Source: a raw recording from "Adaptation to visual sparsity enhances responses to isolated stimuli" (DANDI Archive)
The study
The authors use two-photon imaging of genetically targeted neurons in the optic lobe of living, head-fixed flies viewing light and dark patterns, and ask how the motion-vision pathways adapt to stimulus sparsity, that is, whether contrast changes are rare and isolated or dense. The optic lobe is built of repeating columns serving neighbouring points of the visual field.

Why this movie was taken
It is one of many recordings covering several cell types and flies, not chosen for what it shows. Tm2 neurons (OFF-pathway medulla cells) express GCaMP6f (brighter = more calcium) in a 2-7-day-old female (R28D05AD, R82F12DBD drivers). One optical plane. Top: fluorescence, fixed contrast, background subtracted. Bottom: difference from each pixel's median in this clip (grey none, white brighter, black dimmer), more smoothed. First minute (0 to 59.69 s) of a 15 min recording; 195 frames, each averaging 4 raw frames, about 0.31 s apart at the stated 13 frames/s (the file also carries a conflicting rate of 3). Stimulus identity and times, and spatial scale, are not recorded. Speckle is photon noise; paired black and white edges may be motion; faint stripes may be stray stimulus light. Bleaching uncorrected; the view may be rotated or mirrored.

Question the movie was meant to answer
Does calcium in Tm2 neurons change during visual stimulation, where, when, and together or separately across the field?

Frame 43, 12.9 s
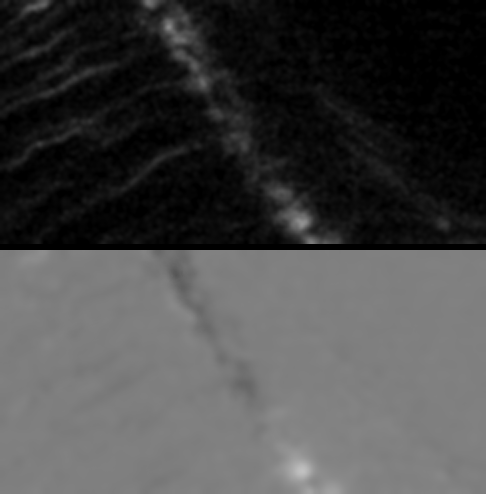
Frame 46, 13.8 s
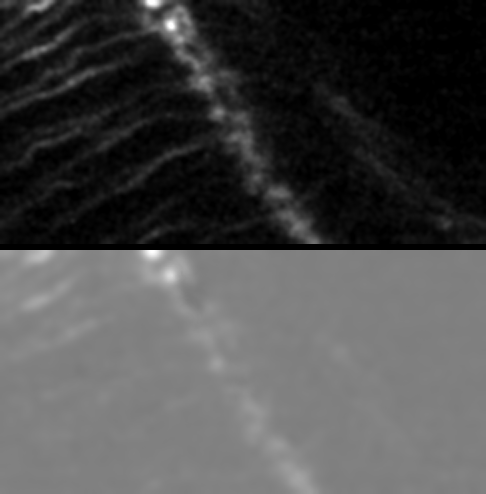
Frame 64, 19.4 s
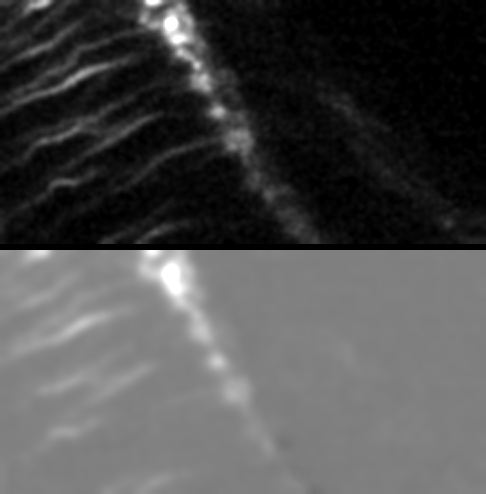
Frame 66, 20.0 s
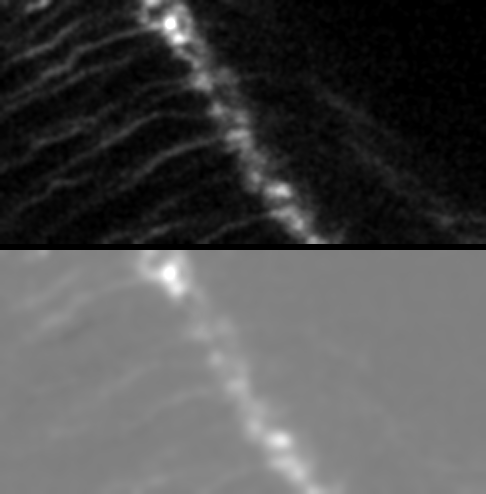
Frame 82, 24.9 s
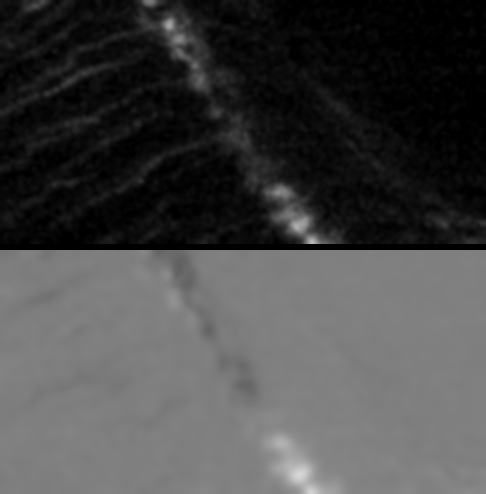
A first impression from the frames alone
Columns ahead of each upward wave dip below their median before being excited. Seen: at 12.9, 24.9, 37.2 and 49.2 s the lowest beads are strongly raised while a stretch ahead of them is below its clip median. The mid-row cluster is visibly dimmer at 24.9 than at 23.7 s, at 37.2 than at 35.7 s, and at 49.2 than at 47.7 s. The dip recurs at the same stage of all four upward waves, and the same cells are excited one or two samples later. Inference: this could be lateral inhibition spreading ahead of the excited columns, or a brightening that precedes the dark edge. Established: Tm2 has an antagonistic surround. The notes treat the dim stretch as rest or inhibition by light and do not link the repeats. A stimulus-locked focus shift is a serious rival, because edge pairs appear in the upper beads at some of these times.

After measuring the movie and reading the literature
Dimness before fly neuron waves is mostly baseline
Before each of four upward activity waves the middle fly visual cells were dimmer than their one-minute median, but no dimmer than in roughly a tenth to a quarter of quiet frames, and only two of the four waves brought a new drop, so inhibition spreading ahead of the wave is not shown.

The decisive tests cannot be run: stimulus times, the full 15 minutes and a calcium-insensitive channel are not available. The onset test that could be run came out against a consistent wave-locked dip: a new drop occurs in 2 of 4 upward waves.

Tm2 cells carry information about darkening to the fly's motion detectors. Here a strong calcium wave crosses the band about every six seconds; at frames 43, 82, 122 and 161 it starts in the lowest beads and reaches the middle beads one sample later.

Seen: in 4 of 4 upward waves the middle beads are 23-31% below their clip median while the lowest beads are raised. The upper-middle beads are not consistently low. But the waves raise the clip median: quiet frames average 10% below it, and the four onsets sit at the 11th to 27th percentile of quiet frames. Twelve of 16 similar dim episodes fall elsewhere.

Against this ordinary reading, the four together are low (uncorrected p 0.02 to 0.06 across reasonable choices, chosen after looking), and frame 161 drops by 0.30. Downward waves show no mirrored dip in 4 of 5, but frame 183 falls by 0.10.

The other OFF-cell movies make the dimness more credible, not the timing. In one Tm2 and one Tm1 fly, cells ahead are at or below the 5th percentile in 5 of 6 waves; the same measure therefore does find a visible dim state. Yet only 1 of 6 drops unusually at onset. In the Tm2 fly dimness mostly builds over several frames, and in 3 of 4 waves reaches the starting cells too; in the Tm1 fly the starting cells were not unusually dim.

Processing: the clip-median display does exaggerate the dip. Averaging four raw frames mixes dip and rise and could hide a brief one. The one-minute excerpt limits us to four upward waves. Lateral shift explains under 2% of mid-row brightness; axial focus remains open. Background subtraction is too small.

Untested: cause. A bright period before the dark edge would lower Tm2 calcium, as published for ON bars (PMC8371135), but that paper saw no ON-bar response in Tm1, so baseline must contribute there. Lateral inhibition is neither shown nor excluded. The source paper was not found; its abstract does not mention this.

Conclusion: the dim level is real in these clips and largely ordinary in the main one. A dip belonging to the approaching wave is not shown.

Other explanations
1. Brightening before the dark edge, lowering Tm2 calcium: about 28%. For: in rec_16123921 dimness builds over several frames (ahead cells -0.35 to -0.54 over frames 122-126; -0.09 to -0.35 over 87-91); in 3 of 4 of its waves the start cells also reached the 5th percentile or lower within the five frames before; Tm2 decrements to ON bars are published. Against: stimulus not recorded; start cells were not unusually dim before rec_16123921 frame 92 or in either Tm1 wave; Tm1 showed no ON-bar response in that paper; the main-movie drop at 161 takes one frame. Cause untested.
2. Lateral inhibition ahead of excited columns: about 12%. For: new drops at 82 and 161; 5 of 6 small negative steps in other movies; ahead cells dim in 5 of 6 while start cells were not always so. Against: no step at 43 and 122; steps mostly ordinary in size; dimness usually starts before any cell is excited. Untested mechanism.
3. Focus or lateral shift: about 5%. For: rightward displacement at 4 of 4 onsets (0.30, 0.35, 0.20, 0.30 px against quiet mean 0.06, sd 0.17); in the upper band it is 0.5-1.75 px, reached in only 6% of quiet frames, and may explain the edge pairs there, though activity can bias it. Against: whole-field or local shift explains 0.2-1.6% of mid-cluster variance and onset residuals stay -0.18 to -0.37. Axial focus cannot be tested without a second channel.
4. Background subtraction: unlikely; the dark corner at onset is 6.2-8.0 raw units (quiet 6.8, sd 1.0) against drops of about 45-80 below the quiet median.

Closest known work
Nearest: PMC8371135 (opened at passages): GCaMP6f in Tm2 axon terminals falls to ON bars (about 13 degrees wide) and rises to OFF bars; Tm1 and Tm4 showed no ON-bar response. Same: Tm2, decrement and increment at the same terminals. Different: known bars, no travelling waves. Left as new: only an onset-locked dip ahead of an OFF wave, which is not established here.
PMC13211874 (opened at passages): says C2 may establish inhibitory centre-surround of several lamina and medulla neurons, citing Arenz 2017, Fisher 2015, Freifeld 2013, Serbe 2016. Same: a candidate lateral mechanism. Different: no dip ahead of an edge in the passages read.
PMC7069908 (opened at passages): review listing Tm2 as a band-pass T5 input; no ahead-of-edge dip in the passages read.
PMC6917495 (abstract only): offset hyperpolarisation in T5, a different cell.

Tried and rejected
Whole-field and local shift regressions: little explained. Dark-corner background: flat. Downward waves: no mirrored dip in 4 of 5. Equal-offset placebo: few independent offsets. Alternative bin blocks and quiet definitions: same direction, p 0.019-0.062 for middle bins. My first statement that start cells are usually dim in the other movies: narrowed after a check. My first statement that background drops are 50-80 units: corrected to about 45-80. Not runnable: stimulus-aligned average, full 15 min, calcium-insensitive marker, receptor block.

